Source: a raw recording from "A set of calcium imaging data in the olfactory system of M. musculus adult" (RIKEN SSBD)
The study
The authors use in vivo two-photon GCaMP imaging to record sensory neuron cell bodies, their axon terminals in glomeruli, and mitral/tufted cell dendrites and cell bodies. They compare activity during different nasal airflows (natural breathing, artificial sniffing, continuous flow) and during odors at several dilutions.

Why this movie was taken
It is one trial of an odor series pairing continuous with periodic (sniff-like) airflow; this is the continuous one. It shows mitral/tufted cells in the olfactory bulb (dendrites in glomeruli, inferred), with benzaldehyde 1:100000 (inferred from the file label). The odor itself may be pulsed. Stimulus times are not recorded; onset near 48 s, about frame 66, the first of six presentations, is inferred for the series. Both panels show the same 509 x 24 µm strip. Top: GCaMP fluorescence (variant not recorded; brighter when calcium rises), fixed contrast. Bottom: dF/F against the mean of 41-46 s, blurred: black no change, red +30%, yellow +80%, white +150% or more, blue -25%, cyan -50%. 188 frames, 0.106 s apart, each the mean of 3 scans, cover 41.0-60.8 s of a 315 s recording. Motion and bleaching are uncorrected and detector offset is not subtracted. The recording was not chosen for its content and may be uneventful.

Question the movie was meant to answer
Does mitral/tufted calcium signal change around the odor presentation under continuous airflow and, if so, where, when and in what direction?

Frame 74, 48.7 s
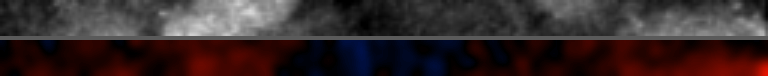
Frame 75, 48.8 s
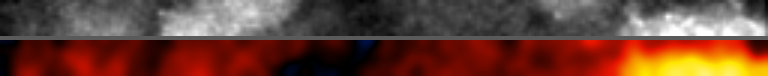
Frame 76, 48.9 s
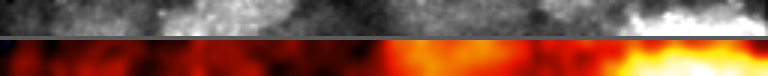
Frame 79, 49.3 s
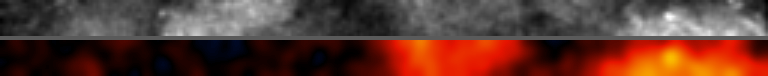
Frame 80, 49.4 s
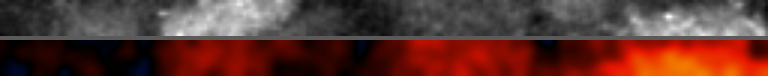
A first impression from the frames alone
The left-hand tufts rise weakly just before the second right-hand burst, as if reporting a shared drive. Seen: the left-hand tufts go from about 2% to 13% at 49.4 s while right-hand signal is still falling (41% to 36%); the right-hand rise starts one frame later, at 49.5 s. The left-hand rise is over by 49.8 s. At 48.7 s both regions start together (7-8%), but only the right-hand one then jumps. Known from the matched periodic trial, per the notes: the left-hand patch follows each artificial sniff by about 20%. Inference: this glomerulus may act as a mechanosensory or airflow readout that reveals hidden pulsing in the continuous-flow condition, while the right-hand glomerulus reports odor carried on each pulse. A focus change is the main alternative.

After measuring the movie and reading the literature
One bulb patch pulses twice in "continuous" airflow
In one odor presentation labelled continuous airflow, a patch of a mouse's olfactory bulb that tracks artificial sniffs in the matched recording brightened twice, together with a strongly odor-responsive region, which may mean that the odor arrived as two puffs, although airflow was not recorded.

What the claim needs and lacks comes first: no nasal pressure, valve or breathing record exists here, and only 1 of 6 presentations is available. The cause is therefore untested.

The first reader saw a bright left-hand patch brighten just before the second burst of the right-hand, strongly odor-responsive region. The brightening is real. From frame 79 to 80 the patch rises from 3 to 24% while the right signal still falls. The step is twice the largest of 160 outside the event, is confined to the patch and holds in 500 of 500 jittered regions. Lateral movement is small; axial focus is untested.

The lead is weaker than it looks. The right region is still decaying from its first burst. With calcium decay removed, its input rebounds in the same frame as the left patch; the left merely peaks sooner. Saturation further blurs the right region's timing. Nor does only the right jump at the first crest: left reaches 26%. What survives is a shared onset within one frame, in 2 of 2 crests.

The periodic movie suggests a meaning. The same field (profile r = 0.90) contains a left patch that follows sniffs every 0.601 s throughout, with peaks that odor does not enlarge. In the continuous movie it shows no such rhythm outside odor, then two crests with half-rises 0.616 s apart. Left, small, right and middle rise in the same order in both movies. Two flow pulses during odor delivery, read out by an airflow-responsive patch, fit this best, at about even odds.

Several measurements disagree. The left crests are 0.525 s apart by peak; other regions give 0.617 to 0.821 s. The far-left region does not keep its rank. The left patch's mean is raised in the first periodic odor cycle, so weak odor sensitivity, and hence two concentration pulses at steady flow, remain a serious rival. Breathing by the animal and circuit inhibition are also open.

Averaging three scans limits timing to 0.106 s and display processing alters amplitudes, but neither creates the second crest.

The probable source, Iwata and colleagues 2017, could not be opened; citing papers say that airflow alone activates many glomeruli, so a sniff-following patch is ordinary. The nearest study opened, in rats, found that modulated airflow patterns mitral/tufted cells whereas continuous flow gave no slow field-potential rhythm. What is left as new is small: two crests in one presentation labelled continuous, a caution about the control rather than a biological discovery.

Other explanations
(a) Two odor-concentration pulses at steady flow, left being a weak odor responder: about 25%. For: onset with odor; raised mean in the first periodic odor cycle. Against: its sniff peaks do not grow in odor.
(b) Two breaths or sniffs by the animal: about 8%. Against: no left rhythm outside odor at 1.66 Hz, and no strong peak at 0.5-4 Hz. No breathing trace.
(c) A circuit event: bulbar rhythm, or inhibition splitting one long response: about 12%. For: the left trough (49.3 s) follows the mid crest (49.1 s); mid's own trough is later (49.6 s), so troughs are not common to all regions. Against: left, small, far left and right troughs fall within one frame.
(d) Focus, motion or scatter: about 4%. Against: confined to the patch while neighbours fall; lateral shift up to 0.2 um. Not settled: axial focus; the rise is uneven (7% in the rightmost quarter, 20-29% elsewhere) and left texture correlation dips to 0.927 at frame 83 (0.964 +/- 0.006 before).
(e) Noise: under 1%.
(f) Left drives right: under 1%, given shared onset.

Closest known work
Nearest opened: PMC3027679, rat: deodorized, respiration-modulated airflow gives some M/T cells a respiration-related pattern; continuous airflow gave no slow LFP rhythm in 27 trials. Same: modulated, not steady, flow patterns the bulb. Differs: rat, electrophysiology, no glomerular imaging. Left as new: two odor-time crests in a sniff-following patch within one continuous-labelled presentation, cause unknown.
PMC13116878 (opened): summarises glomerulus-specific airflow responses; its own subject is basal activity.
PMC7378796 (opened): sniff-locking in mouse OSNs and M/T cells under respiration.
PMC6597857 (opened): artificial inhalation, diverse latencies; clean-air responses in 22 of 231 superficial tufted and 0 of 89 mitral cells.
PMC13330860 (opened): human bulb theta in a single sniff, airflow beats offered as a possible source.
PMC12236928 (opened): concentration coding by early glomeruli; passages seen were odor-delivery methods only.
PMC8127944 (abstract only): plume dynamics and M/T activity.
PMC4299258, PMC2227320: not available.

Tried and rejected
Simple spillover, lateral motion, left saturation and repeated frames, dependence on ROI: rejected. A clean one-frame left lead: rejected by decay correction. A residual 1.66 Hz rhythm in the continuous movie: 10 tests, mid before odor p = 0.013 and small after odor p = 0.022, others p > 0.12; neither survives correction for 10 tests, but weak residual pulsing is not excluded. Half-rise scripts crashed on the periodic mid second crest and were rerun.
Processing: averaging 3 scans limits timing to 0.106 s and blurs ranks; display smoothing, gamma and clipping affect size and the right's timing; baseline choice affects percentages. None makes a second left crest from nothing. The excerpt leaves 1 of 6 presentations, so consistency is unknown. Axial focus is untested.

